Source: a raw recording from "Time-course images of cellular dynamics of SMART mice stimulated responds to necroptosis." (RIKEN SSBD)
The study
The authors made transgenic mice expressing SMART, an ECFP/Ypet FRET sensor built on a fragment of MLKL, whose FRET/CFP ratio rises with RIPK3-MLKL activation, the signalling step of necroptosis. Primary macrophages and embryonic fibroblasts were filmed untreated or with cell-death stimuli, some with a RIPK3 inhibitor or lacking Ripk3 or Mlkl.

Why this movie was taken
It is the untreated condition, for comparison with fibroblasts given TNF + BV6 + zVAD, with or without the RIPK3 inhibitor GSK'872. Cells are wild-type primary mouse embryonic fibroblasts; whether they were primed with IFN-beta is unknown. Left, grey: summed CFP + FRET fluorescence. Right: the same cells, hue showing FRET/CFP ratio relative to the first two frames (blue 0.8 or less, cyan 0.95, green 1.1, yellow 1.25, red 1.4 or more); pixels too dim for a ratio are grey. Widefield, 60x oil, 37 °C; 10 frames at a listed 5 min interval (0 to 45 min, no timestamps), 0.107 µm per pixel after 2x enlargement. It is a small crop and an excerpt, start unknown, of a 60-frame recording, apparently one of two crops of it. Hue is unreliable in dim areas and at moving edges; bleaching is not corrected.

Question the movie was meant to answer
Without a death stimulus, how do the SMART ratio and the shape of the cells behave over time?

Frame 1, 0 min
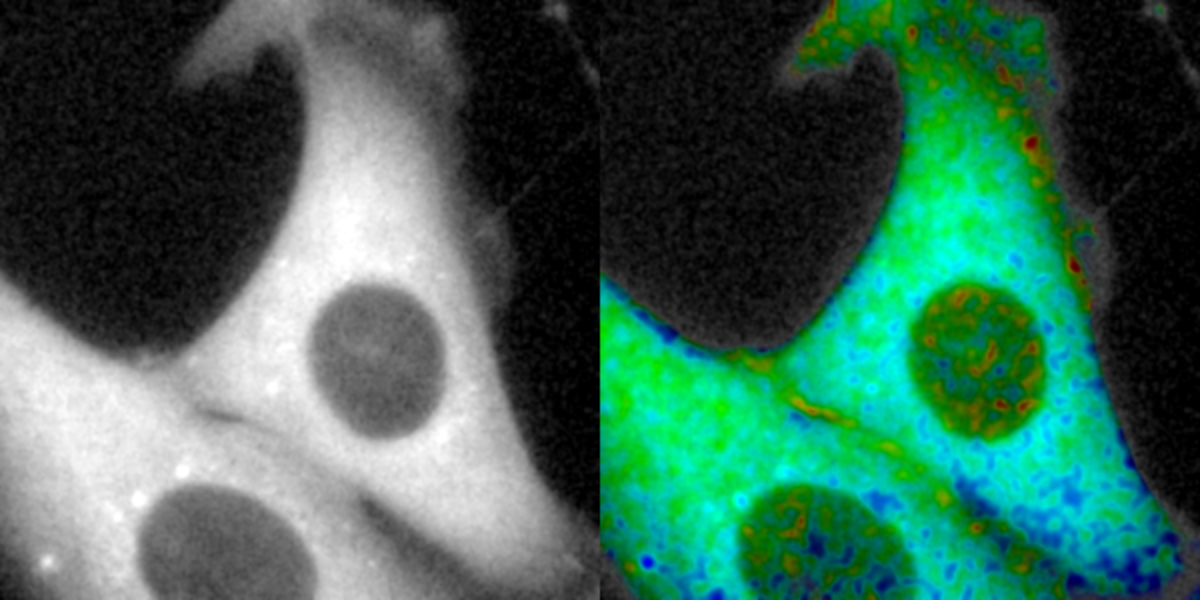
These are two wild-type primary mouse embryonic fibroblasts, adherent cells that spread on the substrate using actin and focal adhesions. They carry SMART, in which a fragment of MLKL links the FRET pair. In necroptosis, as known from other work, TNF signalling with IAPs and caspases blocked lets RIPK1 and RIPK3 assemble; RIPK3 phosphorylates MLKL, which oligomerizes and permeabilizes the plasma membrane, so the cell swells and ruptures. No death stimulus is given here, so the movie tests whether the sensor and cell shape hold steady by themselves, through ordinary motility and repeated illumination.

Both cells look alive and intact. They are well spread and closely apposed along a narrow border, and the upper cell extends a tapering body into a thin, ragged lamella. SMART fills the cytoplasm but is much weaker in the smooth oval nuclei, so the sensor is mainly cytosolic and has not leaked out. The few bright perinuclear spots may be vesicles or lysosomes holding sensor or autofluorescent material.

The cytoplasmic ratio lies mostly near 0.95 to 1.1, close to baseline as normalization to the first frames requires, so only later change is informative. Higher values in the nuclei and thin margins come from weak signal and are not evidence of RIPK3 activity.

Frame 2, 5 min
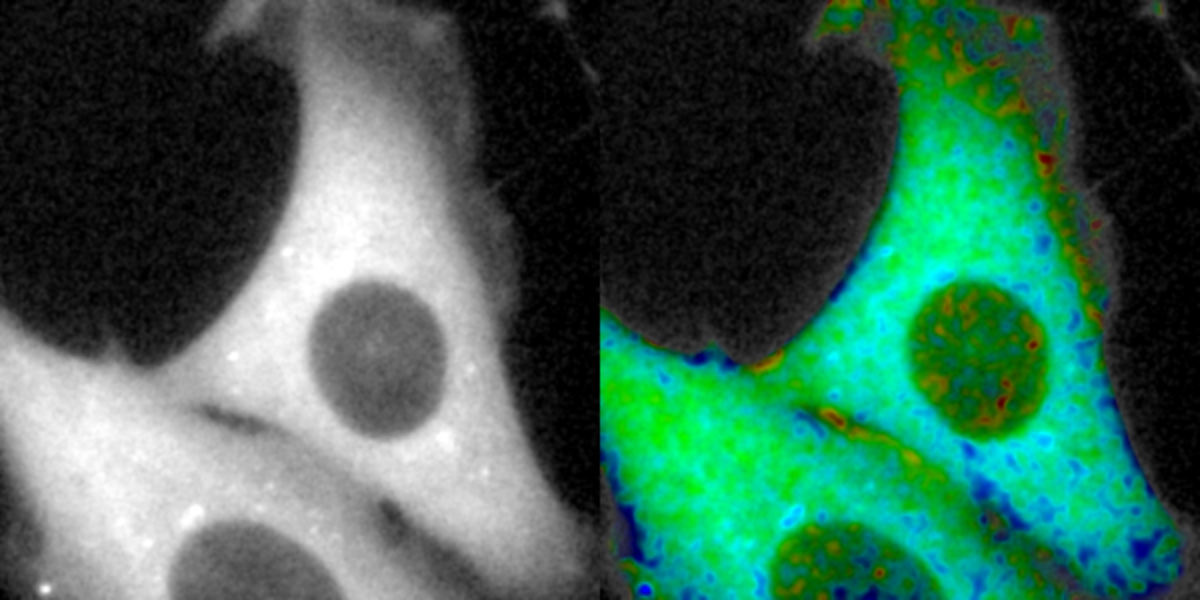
The lower fibroblast is moving along its neighbour. Its nucleus has shifted roughly 5 µm while the upper cell's nucleus has barely moved, so this is cell movement and not stage drift. Its far side has pulled in, leaving only a thin, dim margin where thick cytoplasm lay, and the dim cleft between the cells has widened slightly, as if they were sliding and partly separating. Actomyosin contraction with adhesion turnover probably drives this. A small spike, perhaps a filopodium or retraction fibre, now stands on its free edge near the junction.

The upper cell remodels its margins: the side projection at its tip has shortened, while the thin lamella on the opposite flank reaches slightly farther. The bright spots have moved, consistent with vesicle transport.

The cytoplasmic ratio stays near baseline, and SMART remains inside smooth-edged cells with no swelling. This frame is part of the normalization, so that agreement is weak evidence, but motility has produced no sustained cell-wide rise.

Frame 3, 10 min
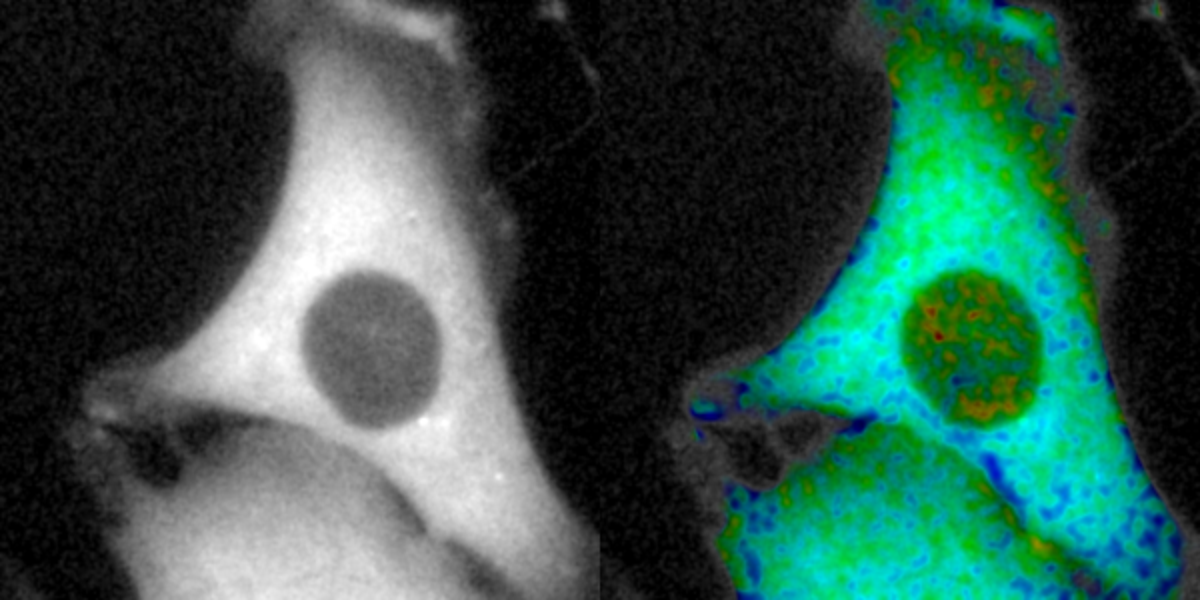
The lower fibroblast has let go of the substrate on its far side and pulled back. The arm that reached out of the crop beside its neighbour is gone, leaving a blunter body whose thick edge has retreated by about 11 µm or more, and its nucleus has moved out of view. Such a fast retreat probably reflects adhesion release followed by elastic recoil and actomyosin contraction.

The separation is only partial. Dim strands still cross the new gaps to the upper cell, probably retraction fibres or stretched contacts. The upper cell now has a pointed arm ending in a thin, ruffled margin where its neighbour lay. It may have protruded into the freed space, been drawn out by remaining contacts, or been partly hidden before. Its tip also forms a bright fold, probably a ruffle.

This is the first frame outside the normalization, and the cytoplasmic SMART ratio remains near baseline in both cells. The retraction therefore occurs without detectable RIPK3-MLKL activation, swelling or loss of sensor.

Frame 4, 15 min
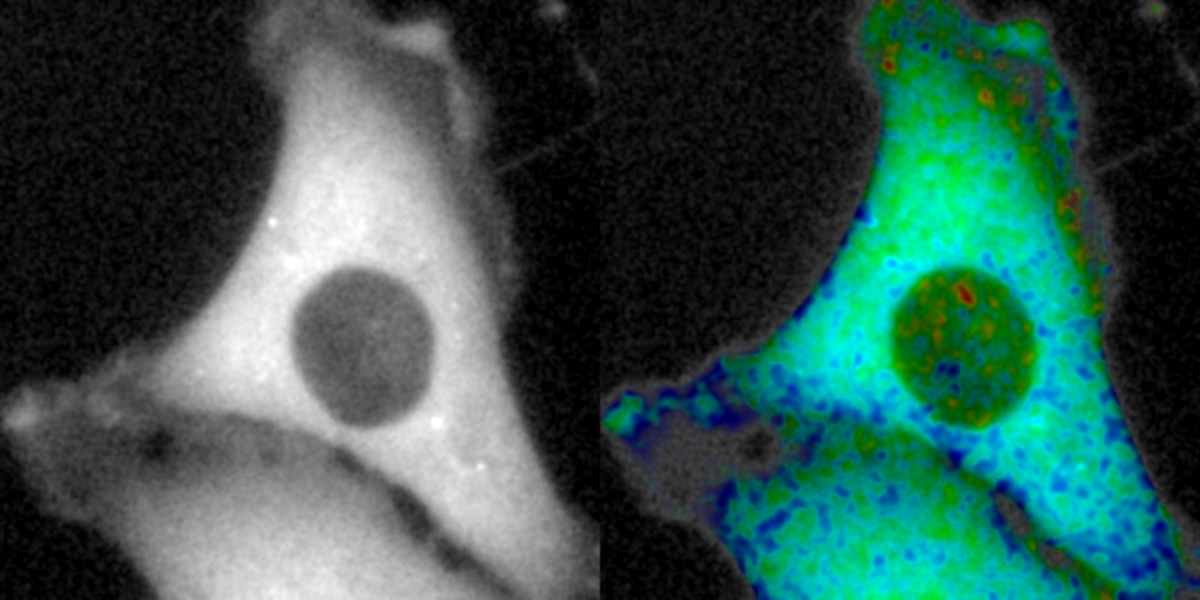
The fibroblasts have switched from pulling apart to spreading again at their junction. A thin, ragged sheet, probably an actin-driven lamella, now fills most of the gaps opened by the retraction, leaving one small hole, and its outer margin has advanced about 7 µm in 5 min. The sheet is continuous with both the upper cell's arm and the lower cell, so its owner is unclear; both may contribute, perhaps overlapping. This filling makes it likelier that some of the dim strands seen at 10 min were early protrusions, not only retraction fibres.

Farther along the border the cells still part: the lower cell's thick body has drawn back a little more and the cleft is clearer. The upper cell's nucleus has shifted by only about 1 µm, so most of the movement is at the margins.

The cytoplasmic SMART ratio shows no rise in either cell. The low values in the new sheet come from a dim, moving edge. Active protrusion and retained sensor indicate living cells.

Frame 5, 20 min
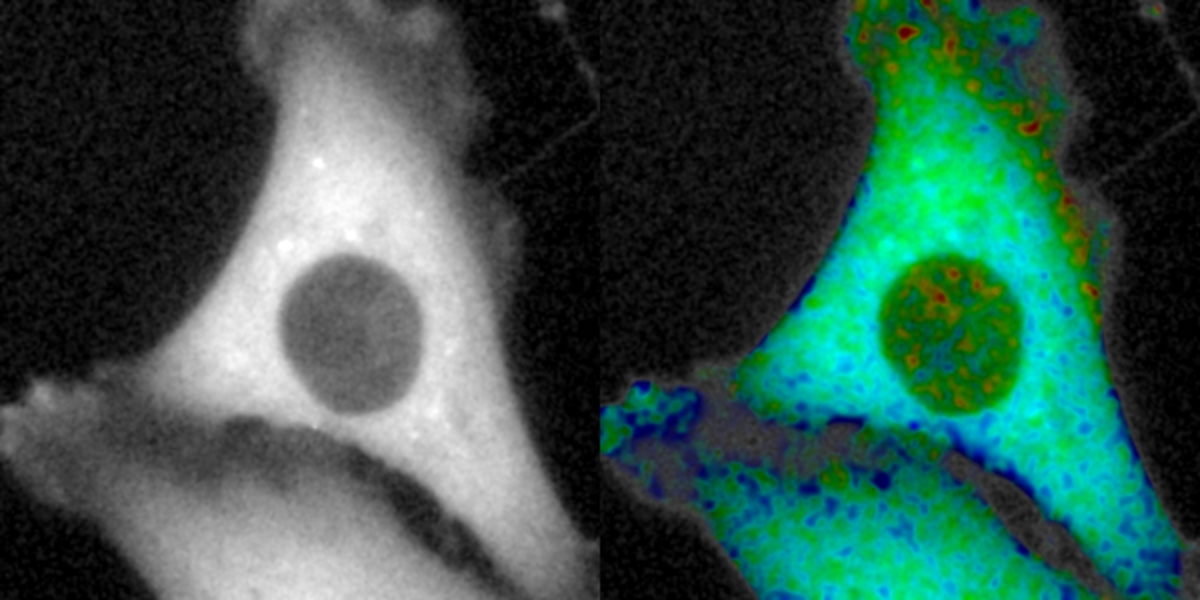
The two fibroblasts keep parting along their thick bodies while a thin sheet still joins them at the far end. The cleft beside the upper cell's nucleus has opened from a slit to about 3 to 4 µm. The upper cell now contributes: its nucleus has moved roughly 1.5 µm away from its neighbour while the thin strand and debris outside the cell stayed put, so this is not stage drift. Actomyosin tension with loosening contacts would explain it.

The sheet's small hole has closed, consistent with continued protrusion, but the sheet is dimmer along the border, probably because it has been stretched thinner or cytoplasm has withdrawn. At the upper cell's tip, the bright fold has spread into a broader lamella, probably a ruffle flattening out, so this cell may be shifting its activity toward that end.

The cytoplasmic SMART ratio stays near baseline in both bodies. The higher flecks at the tip lie in thin, changing lamella and are not evidence of RIPK3 activation. Neither cell swells or loses sensor.

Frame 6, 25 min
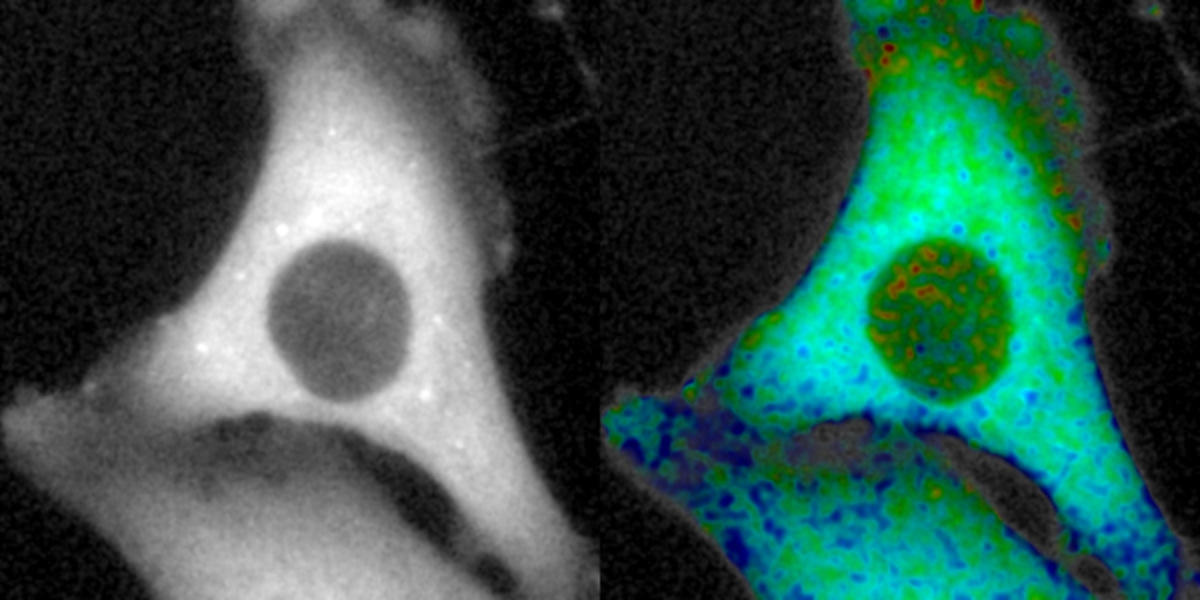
The fibroblasts keep separating along their thick bodies. The upper cell's nucleus has moved another 1.5 µm or so away from its neighbour while debris outside the cell stayed still, and the cleft has widened to roughly 5 µm. A dim bridge crosses the far end of this cleft. It was a faint strand from a small cusp on the upper cell at 20 min and is now broader and brighter, so cytoplasm has probably entered a surviving contact or a small protrusion; simple stretching should have thinned it. Steady actomyosin pulling against a few attachments would fit the widening around it.

At the shared sheet, the outer corner has become brighter, smoother and continuous with the lower cell. This suggests that much of that part belongs to the lower cell, with cytoplasm following its lamella. The upper cell's arm also broadens outward, while the sheet nearest the cleft stays thin. The fine strand beside the upper cell's lamella has pivoted at its inner end, so it is probably attached to that cell.

The cytoplasmic SMART ratio shows no rise; the lower flecks near the sheet lie in dim, changing areas. Both cells retain sensor without swelling.

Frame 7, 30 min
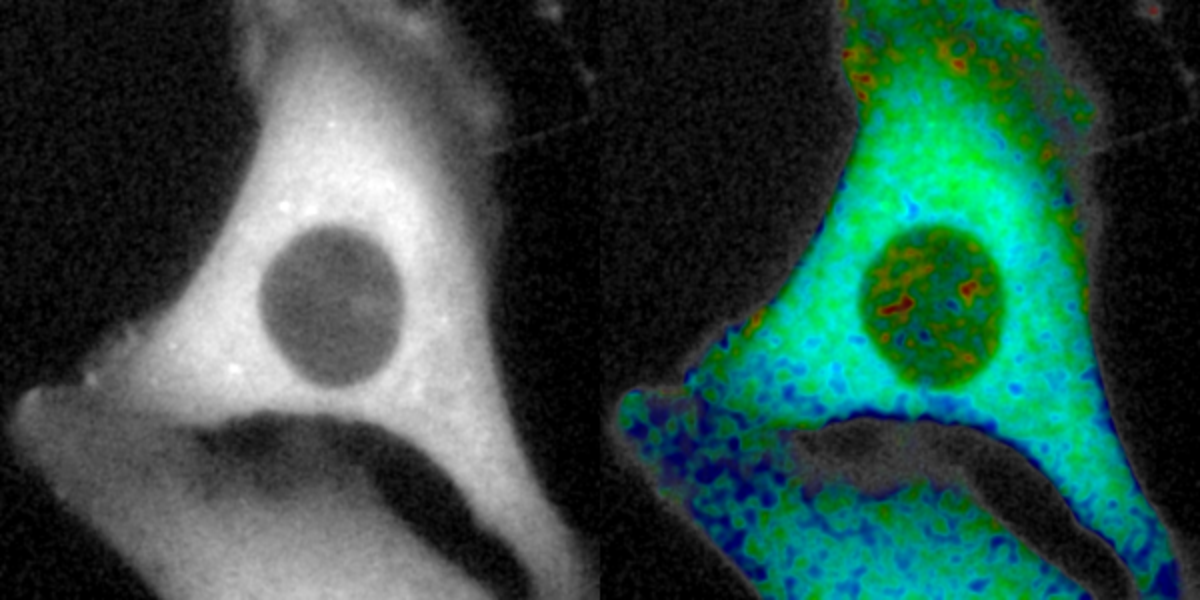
The upper fibroblast keeps pulling away from its neighbour, and one of the remaining links has given way. The dim bridge across the far end of the cleft is gone, so the gap now runs on out of the crop. The cleft has widened to roughly 6 to 7 µm. The upper nucleus has moved another 1.5 µm or so away while debris outside the cell stayed still.

The upper cell's border facing its neighbour is now a smooth concave arch between two arms, the shape expected of a contractile edge held at its ends, probably by adhesions or cell contacts. The thin sheet beneath the arch has dimmed further and dark gaps have spread in it, suggesting retraction, while its outer part still connects the cells.

The upper cell's flank lamella has partly withdrawn, and its tip has broadened on the opposite side, so protrusion is shifting around the margin.

The cytoplasmic SMART ratio still shows no sustained rise. Lower values in the outer sheet come from weak signal. Neither cell swells or loses sensor.

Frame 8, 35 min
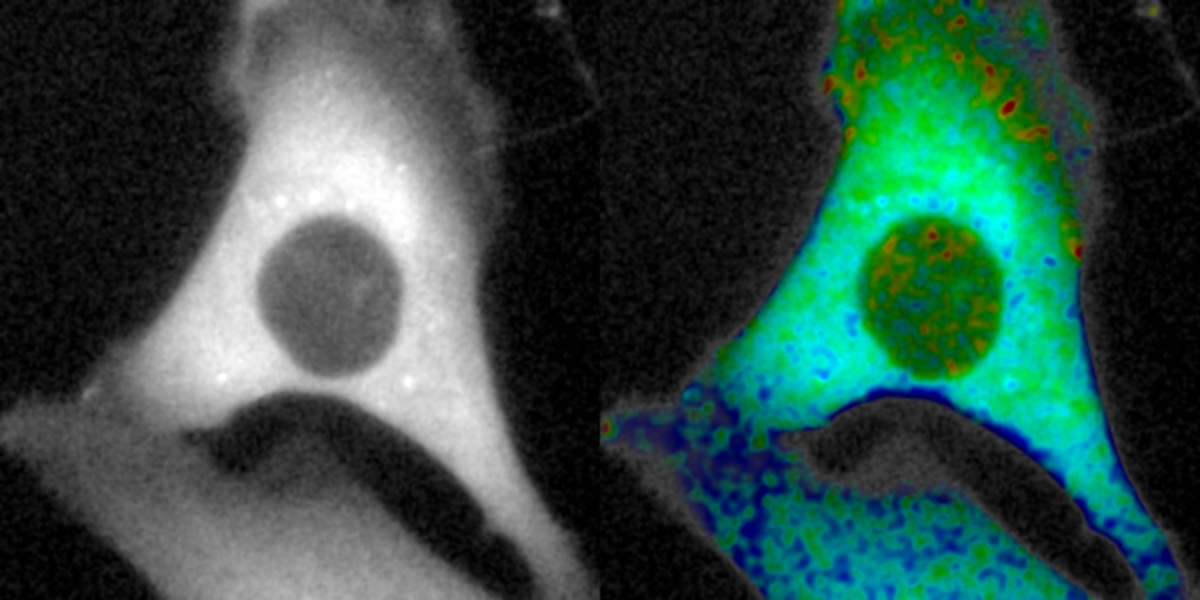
The upper fibroblast is drawing in the edge that faces its neighbour faster than it moves its nucleus. The arch has deepened by about 2 µm and the nucleus has shifted about 1 µm the same way, so the strip of cytoplasm between them has thinned to roughly 1.5 µm. The nucleus is slightly flattened along one lower side. Actomyosin tension along an edge held by the two arms would explain this, with the nucleus perhaps lightly squeezed as it is carried along.

The thin sheet beneath the arch has now largely come free of it, exposing clear substrate. A dim flap remains continuous with the lower cell, which supports that cell owning much of the sheet. The lower cell's outer corner has advanced by at least 1 µm, and contact persists there.

The cytoplasmic SMART ratio still shows no sustained rise; flecks in the thin tip and sheet are unreliable. Tension and detachment therefore proceed without detectable RIPK3-MLKL activation, and both cells keep their sensor without swelling.

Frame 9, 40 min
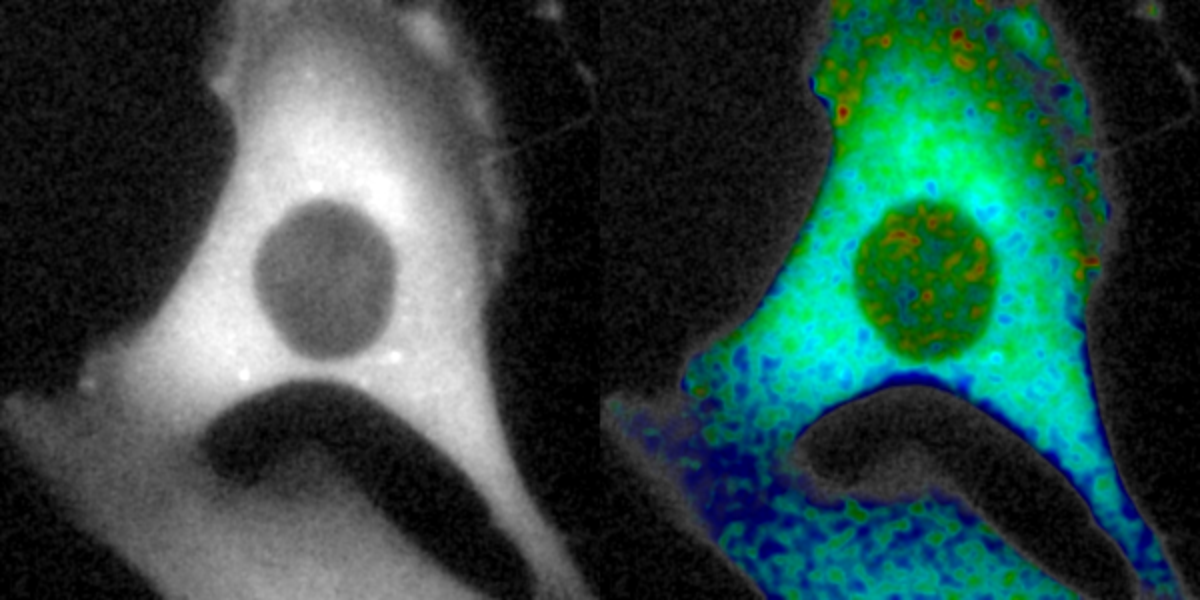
The upper fibroblast's nucleus has kept pace with its retracting edge. It has moved nearly 2 µm farther from its neighbour and the arch about 1.3 µm, so the strip between them has thickened to almost 2 µm. This eases the idea of progressive squeezing, although the nucleus now tapers toward the arch, which may reflect forces transmitted through actin or microtubules. Two bright spots have moved inward by roughly 2 to 3 µm to lie closer beneath the nucleus, consistent with transport or cytoplasmic flow.

The arch has become smoother at its corner, as the ragged sheet there has drawn back, while contact persists farther out through a dim overlap. The upper cell forms a small ruffled lobe at that arm. Its opposite flank lamella has also pushed out again by 1 to 2 µm, with bright folds that are probably ruffles, so the earlier withdrawal was only a phase of cycling.

The cytoplasmic SMART ratio shows no sustained rise, and both cells retain sensor without swelling.

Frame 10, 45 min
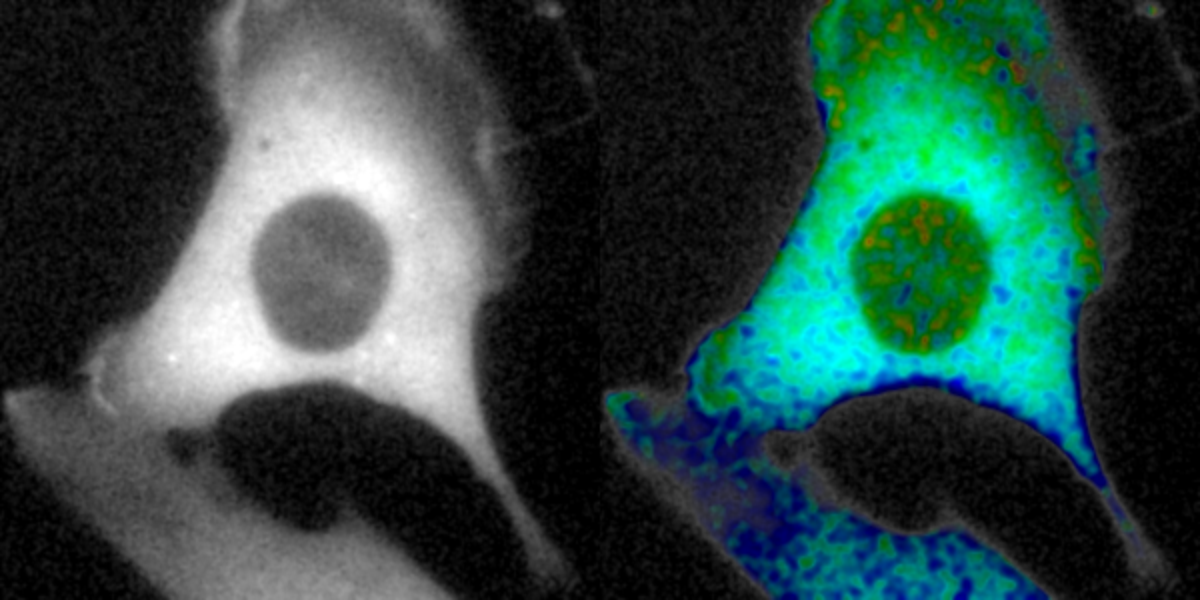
The fibroblasts finish the excerpt still parting, but the lower cell now does most of the retreating. Its dim flap beneath the arch has withdrawn by about 5 to 8 µm, leaving a clear edge and bare substrate, probably through lost adhesion and actomyosin contraction. The upper cell's arch has stalled while its nucleus moved about another 1 µm away, so the strip between them has thickened to roughly 3 µm, further weakening the idea of squeezing.

The upper cell's arm on the far side of the arch has thinned to about half its width, from roughly 5.5 to 2.8 µm, forming a tail with a small flared foot. This suggests cytoplasm withdrawing while a terminal adhesion holds. At the other arm, contact with the neighbour persists beside a new small gap, and the lobe has a bright curved rim, probably a ruffle.

The upper cell's cytoplasmic SMART ratio is where it began, and the lower cell's thin, dim visible part reads slightly lower, so neither shows a sustained rise. Across 45 min, these two untreated cells changed shape substantially yet showed no detectable RIPK3-MLKL activation, swelling or sensor loss.

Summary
SMART is a reporter: its FRET ratio rises when RIPK3 drives the cell's own MLKL to oligomerize and move to the plasma membrane, and phosphorylation of the sensor's fragment itself is not required (PMC6203740). With no sign of that signalling, these two untreated fibroblasts went on with ordinary motility. They began closely apposed (0 min). The lower cell then slid and released its far side, its thick edge retreating by about 11 µm or more (5–10 min), before a ragged lamella refilled most of the junctional gap (15 min). From 20 min the thick bodies parted while outer contact persisted. A bridge across the cleft brightened (20–25 min) and was lost by 30 min, and the upper cell's facing edge became a smooth arch between two arms. Its nucleus moved about 11 µm in all, mostly away from its neighbour, while its opposite end kept remodelling lamellae and ruffles. By 45 min the lower flap had withdrawn and one upper arm had become a thin tail. Actomyosin tension, adhesion turnover and actin-driven protrusion probably produced these changes; none was labelled. Both cells remained intact and kept SMART mainly cytosolic.

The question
The movie answers partly. The upper cell's cytoplasmic SMART ratio stays flat (about 0.98 around the nucleus at both 0 and 45 min); the lower cell's drifts down, from about 0.97 to 0.91 in its visible part (compare 10 with 35 and 45 min). Shape changes strongly through retraction and spreading (10, 25, 35, 45 min), but without swelling, rupture or sensor loss. Stable shape is therefore not the untreated baseline; a stable or slightly falling ratio with continued motility is. The 0 and 5 min frames set the normalization, so later ones carry the evidence. The companion clips sharpen this. With TNF + BV6 + zVAD, a fibroblast's ratio rises by nearly 20% within about 30 min as it shrinks, rounds up and then dims, so a response of that size would have been seen here. With GSK'872 added, the ratio shows no comparable rise over 145 min, even as a cell rounds up and divides. The other untreated clip apparently shows the same upper cell afterwards, and its ratio stays flat for another 45 min. A few partly cropped cells still cannot establish the population's behaviour.

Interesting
1. The cells lose much of their contact while the upper one stays active at its opposite end. This could be contact inhibition of locomotion or chance migration; confidence is low. In the untreated clip that apparently follows, broad contact forms again, which argues against lasting repulsion. Track many colliding and solitary cells, with a Rac or RhoA sensor.

2. The upper nucleus travels with the retracting arch, and the strip between them thins to about 1.5 µm (35 min) and then thickens to about 3 µm (40–45 min). Cytoskeletal forces probably coordinate edge and nucleus. The movement is clear, the mechanism uncertain. Label actin, microtubules and the nuclear envelope, then inhibit myosin II or disrupt the LINC complex.

3. The lower cell's ratio drifts down as its visible part dims, while the upper cell shows a ratio gradient, higher toward its tip, from the start. The upper cell's steady ratio argues against field-wide bleaching as the main cause of the drift. Thinning, background, a changing visible region or channel misalignment are likelier than signalling. Confidence in the pattern is moderate, in any biological cause low. Test with *Ripk3*- or *Mlkl*-deficient cells, a non-responsive sensor, lower exposure and lifetime imaging.

